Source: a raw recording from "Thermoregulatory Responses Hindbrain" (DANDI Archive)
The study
The authors image neurons in the hindbrain of larval zebrafish by two-photon microscopy, one horizontal plane after another, while a heating laser drives a slow, randomly fluctuating temperature stimulus and the tail is tracked. The collection was made to relate hindbrain activity to temperature and to thermoregulatory behaviour.

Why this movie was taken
It is one routine plane (12 of 30) from one fish (Fish39, 6 days post fertilisation, ventral hindbrain; mitfa -/-, so pigment-deficient; elavl3-H2B:GCaMP6s +/-; vglut2a-mCherry +/-), not chosen for its content. Single grey panel: pan-neuronal nuclear GCaMP6s; round spots are neuronal nuclei, brighter as calcium rises. The mCherry channel is not shown. The whole recording runs 0 to 493.3 s in 197 frames, about 2.5 s apart, each averaging 6 raw frames, so fast events are blurred. Pixels are 1 µm (field about 400 µm). The laser is on throughout: 22.2 °C at 0 s, 25.0 °C at 10 s, then roughly 24 to 27 °C, with sampled highs of 26.7 °C at 150 s, 27.2 °C at 180 s and 27.0 °C at 380 s. Tail movements (tail outside the image) were detected at 15, 136, 231, 336-337 and 430 s; small ones may be missed. Fixed contrast, light smoothing; no motion or bleaching correction added; orientation may be rotated or mirrored.

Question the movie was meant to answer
Does the fluorescence of hindbrain nuclei change during the recording, where, and does any change relate to temperature or to tail movements?

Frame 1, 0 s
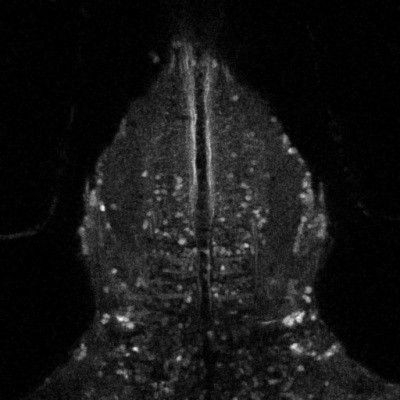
This is a ventral plane through the hindbrain of a living larval zebrafish, where neurons receive sensory input and shape the descending commands for swimming. In other larval zebrafish work, trigeminal neurons detect skin heating and pass it to the hindbrain, where some cells follow temperature, others follow its rate of change, and premotor cells fire with tail movements. The experiment tests whether such responses occur here as the laser drives temperature up and down. Firing lets calcium into neurons, and H2B holds GCaMP6s in the nucleus, so each round spot reports one neuron's recent activity, smoothed over seconds.

The two halves mirror each other across a dark midline. Nuclei are scattered in the medial tissue, with brighter clusters at the lateral edges, while dim, nucleus-poor lateral zones are probably neuropil. Paired longitudinal strands flank the midline and fainter bands cross the tissue, probably axon tracts and commissural fibres; their signal may be stray indicator or mCherry bleed-through.

The fish is at 22.2 °C, about to warm, with no tail movement yet detected. Nuclei already differ in brightness, but one frame cannot separate calcium from indicator expression or focus, so this is only the baseline for later changes.

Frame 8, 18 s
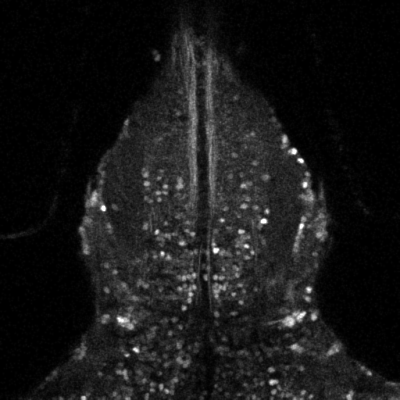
Many hindbrain neurons on both sides of the midline have become active around the 15 s tail movement. The tissue blurs at 15 s, as expected if the swim shook the brain, and by 18 s many medial nuclei are bright, including paired rows beside the midline that were dim at 13 s. Nuclear GCaMP6s lags firing, so these could be premotor cells that drove the swim, or cells receiving a motor copy or sensory feedback from it. A slight focus shift after the movement may have brought some nuclei into view, but the longitudinal tracts and the brightest lateral clusters do not brighten similarly, so calcium probably explains much of the change.

A few nuclei along one lateral edge brightened earlier, by 13 s and so before the detected movement, after the fish had warmed from 22.2 to 25.0 °C. They may respond to heating or to swim preparation; one episode cannot separate these.

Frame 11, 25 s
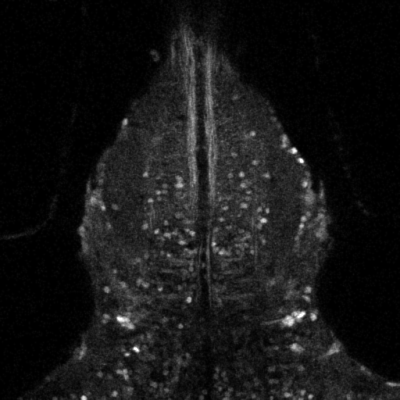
The response around the 15 s swim is subsiding, with no further tail movement detected. The paired nuclei beside the midline dim steadily from 18 s and have mostly gone by 25 s, as have many more caudal medial nuclei. The strongest responders lose about half of their rise within one frame step and three-quarters within 5 s, a smooth fall that fits neurons that have stopped firing and are clearing nuclear calcium.

Crossing fibre bands become easy to see again where those rows were. Depth explains little of this, because the midline tracts keep almost the same form from before the swim through 25 s; the fibres were mainly outshone by active nuclei. A lateral medial cell on one side dims in place in the same way.

Two nuclei on the lateral edge, just rostral to the cells that lit up before the swim, brighten only with it, peak at 18-20 s and are slower to fade, still bright at 25 s. Their timing makes them swim-related rather than warmth-related candidates; the temperature changes little over this stretch, from 25.0 °C at 10 s to 24.7 °C at 20 s.

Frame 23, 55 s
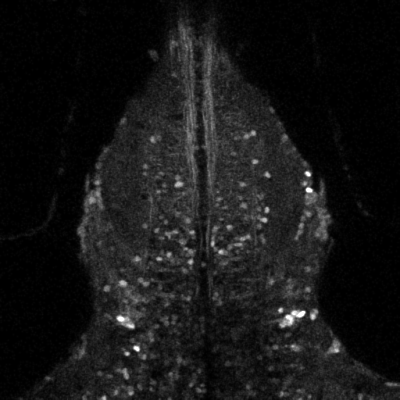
The hindbrain's swim-related neurons finish clearing calcium while the tissue drifts a little in depth. The rostral lateral-edge pair that lit up with the swim fades smoothly to baseline by 30 s, as expected of calcium decay. Between 25 and 30 s a different edge nucleus, farther caudal on the same edge, goes from dim to bright and other nuclei appear or vanish on both sides; the medial layout shifts over the same frames with no tail movement detected, so drift probably explains much of that replacement.

From 30 to 55 s the medial layout holds better, so single-cell changes are more credible. A small edge trio can now be followed. Its most rostral nucleus brightens briefly near 40 s, falls by 45 s, then becomes intense by 55 s, while the most caudal one is bright for most of the period and the middle one changes on its own schedule. Independent calcium activity is therefore plausible.

The fish warms from 24.1 °C at 30 s to 25.4 °C at 50 s. The rostral cell's stronger bout falls near that small rise, which is suggestive of heat sensitivity but no more, because its first bout had already come and gone on the way up.

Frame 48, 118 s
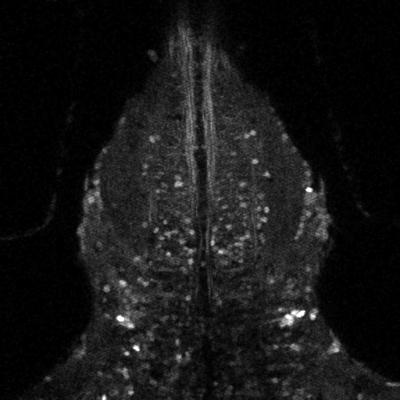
The hindbrain population stays in a largely resting state, with no tail movement detected and no broad rise in either half. The lateral clusters stay bright and the medial layout mostly persists, although the midline tracts change form abruptly at 68 s and again at 91-98 s, so the brain still slips in depth without a detected swim. The medial nuclei that brightened after the first swim do not light up at these slips, which argues that depth alone did not produce that response.

The most rostral nucleus of the lateral-edge trio stays intense to 65 s, fades by 68-73 s and remains dim until 88 s. It brightens moderately at 93-98 s, strongly at 108-113 s, and is dim again by 118 s. The most caudal of the trio is bright at both ends but dips with layout changes near 73 and 98 s, so depth affects it more.

Temperature is nearly flat at 24.6-24.9 °C while the rostral cell is quiet at 73-88 s, and its strongest bout comes as the fish warms from 25.0 °C at 100 s to 25.7 °C at 110 s. That timing is compatible with heat sensitivity, but the cell dims by 118 s although the temperature stays near 25.6 °C, so a steady readout of warmth is unlikely.

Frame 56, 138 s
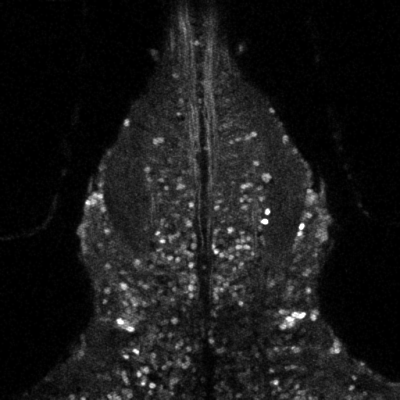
Many hindbrain neurons brighten around the second detected tail movement, at 136 s, repeating the pattern seen after the first swim. From 118 to 131 s the medial population is nearly steady, with no broad build-up; a single medial nucleus is bright at 133 s, about 3 s before the detected swim, but the layout also shifts slightly then. At 136 s the tissue blurs, and by 138 s bright nuclei fill the medial tissue on both sides, including rows beside the midline.

Part of this is displacement, and much more than at the first swim: the midline tracts change form sharply, caudal crossing fibres give way to nuclei in one frame step, and the edge trio is lost. The recurrence of a broad response still favours a motor-related one, because the first came with almost no change in the tracts.

The best candidates for calcium are two neighbouring lateral medial neurons on one side, visible throughout and far brighter in place. The more caudal of them also lit up after the first swim. They could carry motor commands or sensory feedback. Temperature is steady around the swim, 25.6 °C at 130 s and 25.9 °C at 140 s, so a heat step is unlikely to have driven this response.

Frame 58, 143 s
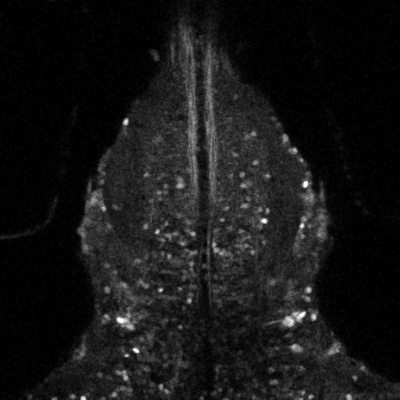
The hindbrain appears to be settling after the 136 s swim, in two phases. From 138 to 141 s the layout holds and many medial nuclei dim slightly in place, as would be expected if their neurons had stopped firing and were slowly clearing calcium. By 143 s, with no further tail movement detected, tissue displacement probably dominates: medial nuclei fade or vanish on both sides, crossing fibres return, the midline tracts change shape, and a bright nucleus appears along the rostral lateral edge. A thin process, faint at 141 s, now reaches medially from a caudal lateral cluster, probably a neurite brought into the plane.

Of the two lateral medial neurons, one stays bright but the other collapses within one frame step, faster than nuclear GCaMP6s usually decays. My earlier case for calcium in that pair is therefore weaker, because depth may have contributed to their brightening too. A similar reshuffling followed the first swim, so a swim-related response remains plausible but is mixed with movement.

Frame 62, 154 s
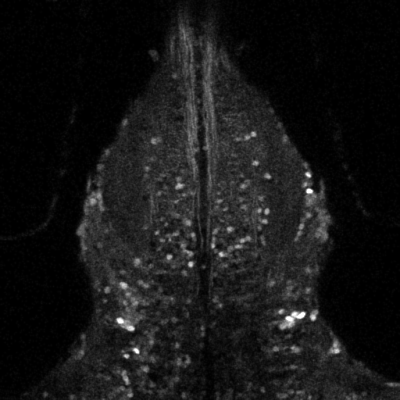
The hindbrain keeps settling after the 136 s swim, now as a gradual drift, with no further tail movement detected. Caudal medial nuclei fade, the neurite beside the caudal lateral cluster disappears, the fine midline strands change course, and other nuclei sharpen beside the midline, all pointing to slow movement through depth.

The lateral medial neuron that was still bright at 143 s dims steadily in place, while its two immediate neighbours remain visible with little loss. Its slow fall suits nuclear calcium clearing after swim-related firing better than its partner's abrupt loss did, though drift could contribute.

As the fish nears 26.7 °C at 150 s, new nuclei brighten along one lateral edge from 148 s. They might be heat-responsive, but the bright nucleus between them dims, and an edge nucleus on the opposite side also fades, so replacement by drift is at least as likely. No broad rise accompanies this temperature high.

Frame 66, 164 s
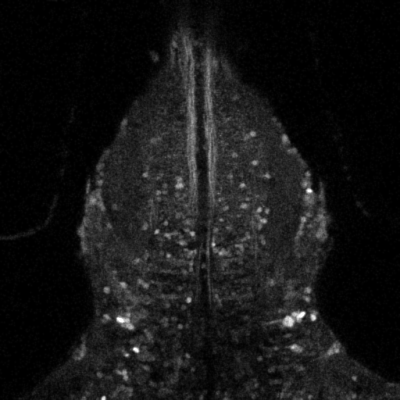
The hindbrain holds a steady resting pattern until 161 s, then its tissue probably slips abruptly in depth between 161 and 164 s. In that single step, neurons flanking the midline vanish on both sides, crossing fibres reappear caudally, the midline strands change course and the neurite beside the caudal lateral cluster returns. Much of this layout was also present at 143 s, suggesting the brain moves between recurring depths, here without a detected tail movement. The broad brightening that follows swims does not accompany it.

The best calcium candidate comes earlier: the more rostral of two bright lateral-edge nuclei fades stepwise between 156 and 161 s while its neighbour and the medial layout hold. Its decline follows cooling from 26.7 °C at 150 s to 25.6 °C at 160 s, so a heat-responsive neuron that stopped firing is a reasonable reading, although one episode cannot establish it.

The lateral medial neuron that dimmed after the swim had reached its pre-swim level by 156-161 s and changes little across the jump. Its decline therefore owed little to depth and fits calcium clearance.

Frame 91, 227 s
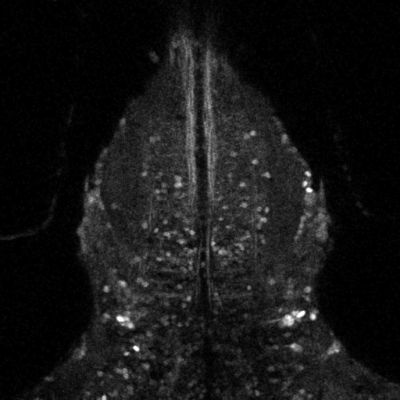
A small group of lateral-edge neurons goes through repeated brightening while the wider hindbrain rests, but its members do not behave as one. The most rostral nucleus brightens by 169-174 s, stays intense to about 184 s and is dimmer by 189 s. The fish warms from 25.5 °C at 170 s to 27.2 °C at 180 s and cools to 26.3 °C at 190 s and 25.1 °C at 200 s, so this bout brackets the warm peak, although it begins before the peak and possibly before the warming.

The middle and caudal nuclei are less clearly linked to heat. Both dim by 186 s, while the medial layout is changing and the caudal neurite briefly disappears, and both are bright again at 196-201 s as the fish cools. Depth probably contributes to their changes.

All three are dim at 211-216 s and bright together by 227 s, when the temperature is only 25.4-25.8 °C and not rising. Warmth therefore does not explain this bout. It comes about 4 s before the 231 s movement, so swim preparation or spontaneous firing remains possible.

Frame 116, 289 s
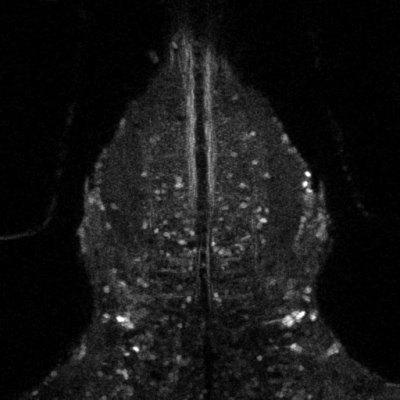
The hindbrain responds to the third detected swim, at 231 s, and the response peaks in the next frame, at 234 s. Medial nuclei light up on both sides, including rows beside the caudal midline, and more strongly on the side opposite the edge trio. There a lateral medial neuron and two lateral-edge neurons rise from dim to intense, while the lateral medial cell that fired after the first two swims stays at baseline. A more rostral edge pair on the trio's side also brightens. The midline tracts barely change, so displacement is small and calcium explains most of the rise. Responders lose about two-thirds of it by 239 s and nearly all by 244 s. The temperature is flat, 25.4 °C at 230 s and 25.1 °C at 240 s, so heat did not drive this response. A different set of cells from the earlier swims could mean a turn in another direction, but tail direction is not given.

The rest of the interval is quieter. A shift in depth without a detected movement near 267-269 s leaves the caudal member of the edge trio brightest. The rostral one is bright at 247-262 s, around 26.2 °C at 260 s, dims by 274 s, and is bright again at 282-289 s at only 25.2 °C, which weakens a simple heat response. One lateral medial neuron, the one silent after this swim, brightens in place from 284 to 289 s beside steadier neighbours, probably a spontaneous calcium rise.

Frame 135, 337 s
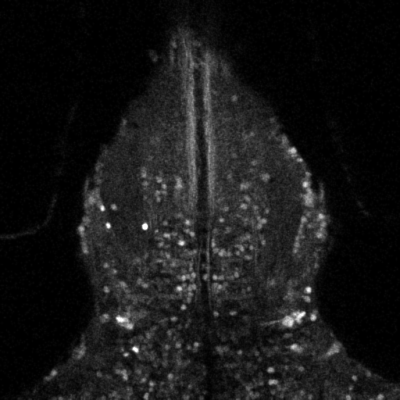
The hindbrain mostly rests until a fourth swim response at 336-337 s. The lateral medial neuron that was rising at 289 s peaks at 292-294 s and fades in place by 305 s, completing what was probably one calcium bout without a swim. The rostral two of the edge trio also dim by 305-310 s. The caudal one brightens at 305 s with a small layout change and then declines through 332 s as the tissue drifts back, so depth may account for much of its change. The rostral cell stays dim while the fish is at 24.5-25.2 °C, from 310 to 330 s.

With the swim, nuclei light up beside the caudal midline within a single frame. The midline tracts keep almost the same form, so displacement is small and the response is mostly calcium. Two lateral-edge nuclei and one lateral medial nucleus on the side opposite the trio become intense, while a neighbour beside the edge pair changes little. These cells also responded at 231 s, and the lateral medial cell that fired after the first two swims is again silent. They are therefore probably swim-related neurons recruited by some swims and not others, perhaps according to direction, though tail direction is not given.

The fish was warming here, from 25.2 °C at 330 s to 26.5 °C at 340 s, so heat could have helped trigger the swim; the same cells fired at 231 s without warming.

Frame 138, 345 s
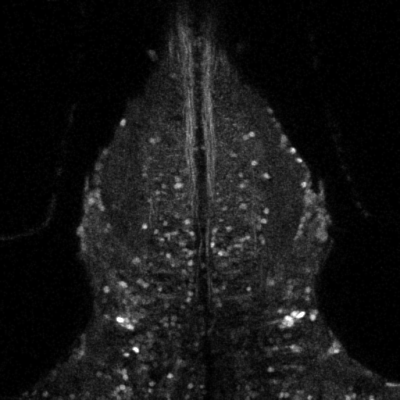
The hindbrain is clearing calcium after the 336-337 s swim. The rows of nuclei beside the midline persist at 340 s and have largely dimmed by 342 s, letting the crossing fibres show again. The midline tracts change only gradually, so this is mostly a fall in nuclear calcium, with slow drift added by 345 s. Responding nuclei keep about half of their rise at 342 s and a quarter at 345 s, similar to the decay after earlier swims.

The intense lateral medial neuron stays bright through 342 s, then dims strongly by 345 s while the surrounding layout holds. The two lateral-edge nuclei on the same side fall over the same few seconds. Their shared timing supports swim-related firing in all three.

Rostral nuclei on both lateral edges begin to rise at 337 s, peak at 340 s or soon after and dim more slowly; those beside the trio are clearly fading by 345 s. The same rostral edge cells brightened after earlier swims, so they are probably swim-related neurons with slower dynamics, and being bilateral they do not suggest direction. The fish is at 26.5 °C at 340 s after warming, but heat alone is an unlikely cause because these cells respond to swims at steadier temperatures too.

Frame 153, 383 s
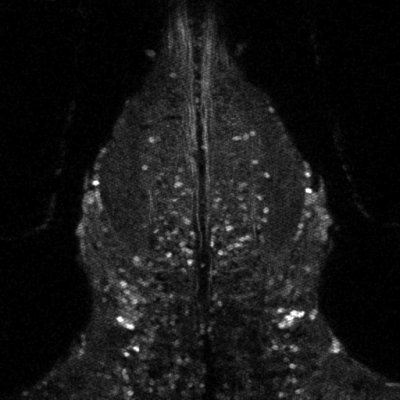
The resting hindbrain shows no broad rise as the fish warms to 27.0 °C at 380 s, and no tail movement is detected. The clearest candidate heat responder is one lateral-edge neuron, the most rostral of the earlier trio. It is moderately bright at 350-355 s, dims by 360-365 s, brightens again from 370 s and is intense at 375-380 s. The fish is at 26.4 °C at 350 s, 25.2 °C at 360 s, 26.8 °C at 370 s and 27.0 °C at 380 s, so this cell rises and falls with temperature here, modest but direct support for heat-driven calcium.

Its caudal neighbour does not follow. It stays intense from 350 to 367 s, straight through the cooler reading at 360 s, dips at 370-372 s as the fish warms, and is bright again by 378 s. Depth or unrelated firing explains it better.

By 380-383 s an edge nucleus at a similar level on the opposite side also becomes intense. Over the same frames the midline tracts change shape and medial nuclei newly appear, and this nucleus was also bright at earlier times when the tissue lay at a similar depth but was cooler. It has probably drifted into the plane, so a bilateral heat response is not supported.

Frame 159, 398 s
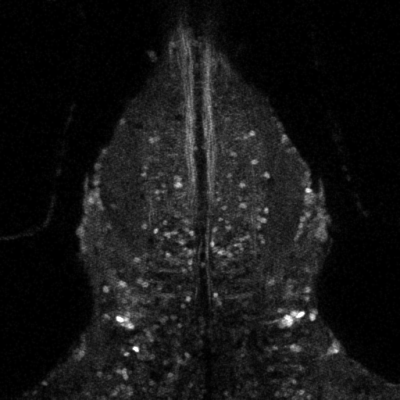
The rostral member of the lateral-edge pair probably stops firing and clears its calcium after the 380 s temperature high, while its caudal neighbour stays bright. The rostral nucleus is still intense at 388 s, dims by 390 s and is faint by 393-395 s. Tissue depth matters less here: the rostral nucleus stays bright through a layout change at 385-388 s, yet is dim at 393-395 s, when the medial cells and midline tracts again resemble those at 383 s. The two neurons therefore probably have different calcium dynamics. The fish cools from 27.0 °C at 380 s to 26.1 °C at 390 s, so the fall accompanies cooling and fits heat sensitivity, although 26 °C is still warm for this recording; the cell may follow change in temperature more than its level.

The intense nucleus on the opposite edge dims by 385 s and returns at 395 s with the 383 s-like layout, while the temperature is falling. This supports drift and weakens the bilateral heat idea.

By 398 s the layout slips again and the caudal neurite reappears, without a detected tail movement; the wider hindbrain shows no broad response.

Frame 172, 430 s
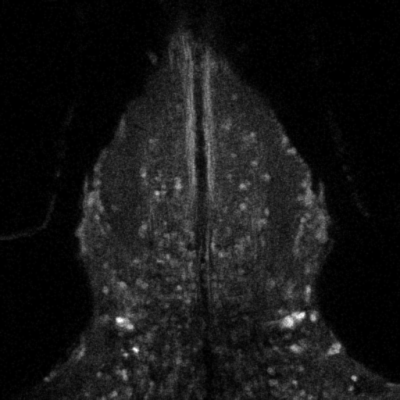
The hindbrain stays in its resting pattern until the swim detected at 430 s, with single-neuron changes mainly along one lateral edge. The rostral edge neuron, faint after 393 s, brightens again at 403-408 s, falls by 410 s and is dim by 423 s. The fish warms from 25.9 °C at 400 s to 26.5 °C at 410 s and then cools to 26.0 °C at 420 s and 25.7 °C at 430 s. The bout therefore comes during warming, and rather than weakening the link to temperature it adds another tentative match.

Its caudal neighbour stays bright to 415 s, then dims stepwise to near baseline by 425 s. Fibres and medial nuclei shift over the same seconds, so drift probably contributes to that loss, and the cell's level has not followed temperature elsewhere.

No broad rise precedes the swim. At 430 s the crossing fibres and medial nuclei blur together on both sides, as expected if swimming moves the brain. Neurons driving this swim could already be firing, because nuclear GCaMP6s lags and motion may hide small rises, so this frame cannot show which cells took part. The swim itself comes during slow cooling.

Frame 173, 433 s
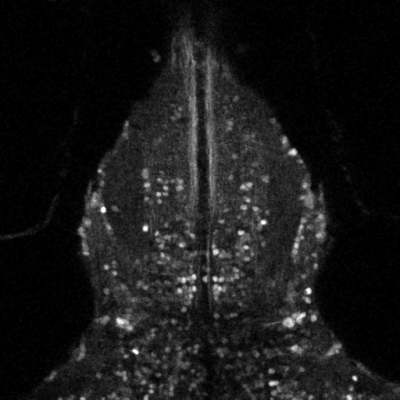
The hindbrain shows a bilateral swim-related response 2-3 s after the 430 s movement. As the motion blur clears, nuclei brighten through the medial tissue on both sides, and paired rows again outshine the crossing fibres beside the caudal midline. The midline tracts shift modestly, more than at the 15, 231 and 336 s swims but much less than at 136 s, so displacement adds to the picture without explaining it. The same nuclei also stayed dim during larger shifts in depth that came without a swim. They could carry a motor command, motor copy or sensory feedback.

The longitudinal tracts and bright caudal lateral clusters change little, so the whole tissue has not simply brightened. Two lateral medial neurons at nearly mirror positions go from dim to bright. Each has a history: one responded after the 15 and 136 s swims but not the 231 or 336 s swims, the other after the 231 and 336 s swims but not the first. Here both respond, as does an edge nucleus near the second. In other larvae, hindbrain turning neurons are activated on the side toward which the fish turns (PMC4841782), so side-selective recruitment could reflect turn direction, but tail direction is not given. The fish is cooling slowly, from 25.7 °C at 430 s to 25.2 °C at 440 s, so heating did not drive this response.

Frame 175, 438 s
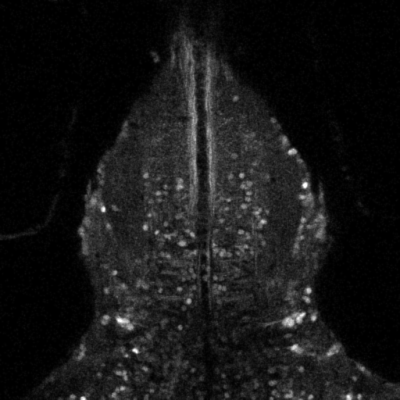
The hindbrain's swim response is subsiding as its neurons clear calcium. From 433 to 438 s the paired rows beside the caudal midline stay in place but dim on both sides, while the bright caudal lateral clusters change little. Responders keep about 60% of their rise at 435 s and a third at 438 s, much as after earlier swims. Crossing fibres show again as the nuclei over them dim. The midline tracts hold nearly the same form from 435 to 438 s, so a slip in depth is not needed to explain the return.

The two near-mirror lateral medial neurons both dim stepwise in place through 438 s, which is the behaviour expected of swim-driven calcium. The edge nucleus near one of them fades more slowly, so its firing may have outlasted the swim or its calcium may clear more slowly.

On the opposite edge, the middle cell of the earlier trio goes from moderate to intense between 435 and 438 s without any matching slip. A delayed response to the swim is therefore plausible, though this cell has also brightened at rest. The fish is cooling slowly, so warmth is an unlikely cause.

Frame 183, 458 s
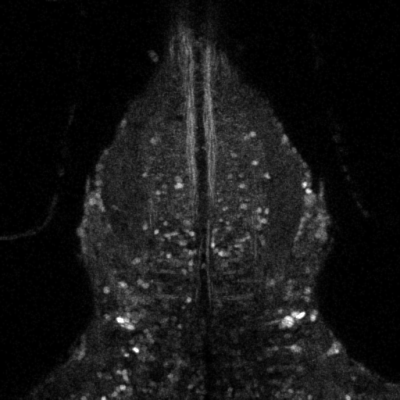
The hindbrain returns to its resting state after the 430 s swim, with no further tail movement detected. By 440-445 s the last medial nuclei have faded and crossing fibres stand out. The lateral-edge nucleus that lit up with the swim fades slowly, and is near baseline only by about 456 s, so its calcium outlasts that of the medial neurons by more than 10 s. Sustained firing after the swim or slower clearance in that cell would explain this. From 440 to 448 s the medial layout holds, with no broad rise.

On the opposite edge, the middle cell of the earlier trio stays intense through 451 s, which suggests a prolonged calcium rise that began after the swim. By 456 s its immediate caudal neighbour also becomes bright. This could be a second neuron firing, but between 451 and 456 s the layout drifts, with other nuclei appearing and some medial ones vanishing, so depth is at least as likely. The rostral trio cell, the best heat candidate, stays dim.

The temperature is low and nearly constant, 25.2 °C at 440 s and 24.9 °C at 450 and 460 s, so neither bright cell is responding to heating.

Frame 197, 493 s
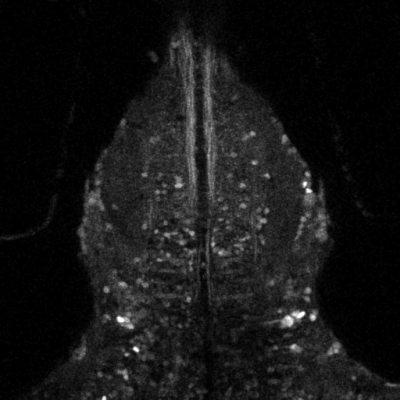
The hindbrain ends the recording at rest, with no detected tail movement: crossing fibres, the caudal neurite and most medial nuclei persist, and swim-associated rows do not return.

Two lateral-edge neurons still change. At 463 s the more rostral of this pair stays intense while its caudal neighbour dims; both are bright at 471 s, only the caudal one remains noticeable at 476 s, and both are inconspicuous by 481-488 s, then bright again at 493 s. The caudal cell brightens and dims with the drifting medial layout for most of this time, so depth explains much of its change, but at 488 s a similar layout lacks the bright pair, so some of it is probably calcium. The temperature hardly moves, 24.9-25.2 °C, so these bouts are not driven by heating. The rostral trio cell that brightened near several warm periods stays dim until a small rise at 493 s.

Overall, swims reliably recruit medial neurons on both sides, with calcium the main cause and displacement adding to it, most strongly at 136 s. Only one edge neuron tends to be bright when the fish is warm, with clear exceptions, so it remains a tentative heat responder.

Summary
Hindbrain neurons combine sensory input, including heat signals known from other work, into commands for swimming; nuclear GCaMP6s reports their firing as slow calcium changes. In this plane the resting population was mostly stable, with a few neurons apparently active in separate bouts. After each swim, at 15, 136, 231, 336-337 and 430 s, many medial nuclei on both sides brightened, with rows beside the caudal midline outshining the crossing fibres. They lost about half of the rise within roughly 3-5 s and nearly all within 10-15 s. The tissue also moved, strongly at 136 s and modestly at 430 s, but the midline tracts barely changed at 15, 231 and 336 s, when the same kind of response appeared. Depth shifts without a detected swim, as at 68, 164, 385 and 398 s, did not light up these nuclei. One lateral medial neuron also rose and fell at 284-305 s without a swim. Lateral-edge neurons on one side brightened repeatedly throughout.

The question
Fluorescence does change, and the widest changes follow tail movements, in medial nuclei on both sides and in lateral-edge and lateral medial neurons. A core set of medial and edge nuclei rose strongly after all or most swims and hardly changed at depth shifts between them, so calcium is the main cause; displacement prevents exact amounts, especially at 136 s. At 2.5 s per frame, whether firing preceded movement is unresolved. Temperature had no detectable effect on the population as a whole. One edge neuron, the rostral member of a trio, tended to be brighter when the fish was warm (correlation about 0.4 outside swims), most clearly at 350-395 s, but it was also bright near 25.2 °C at 282-294 s and dim at 211-221 s at similar warmth. As one cell among more than 200, with temperature known only every 10 s, it is a candidate, not a demonstrated heat responder. Swims came with warming (15, 336 s), little change (136, 231 s) and cooling (430 s).

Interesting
1. Swims recruit different neurons. One lateral medial cell responded after 15, 136 and 430 s but not 231 or 336 s; a near-mirror cell on the other side responded after 231, 336 and 430 s but not 15 s. Turn direction is a likely reason, since other larvae have hindbrain neurons active on the side of a turn (PMC4841782). Confidence is high for selectivity, low for its cause, as tail direction is not given. Tail angle traces for each swim would test this.

2. Neighbouring lateral-edge neurons differ. The rostral one's bouts are poorly explained by depth and lean towards warmth, whereas the middle and caudal ones follow depth in part and do not follow temperature. Confidence is moderate to low. Volumetric imaging with repeated heat pulses and constant-temperature controls would separate these.

3. Caudal lateral clusters stay bright through swims, and a neurite beside one repeatedly reappears. A nuclear indicator should not normally fill neurites, so this may be leaked indicator or bleed-through from vglut2a-mCherry, which would suggest glutamatergic cells. Confidence is high for persistence, low for identity. The mCherry channel and single-colour controls would distinguish these.

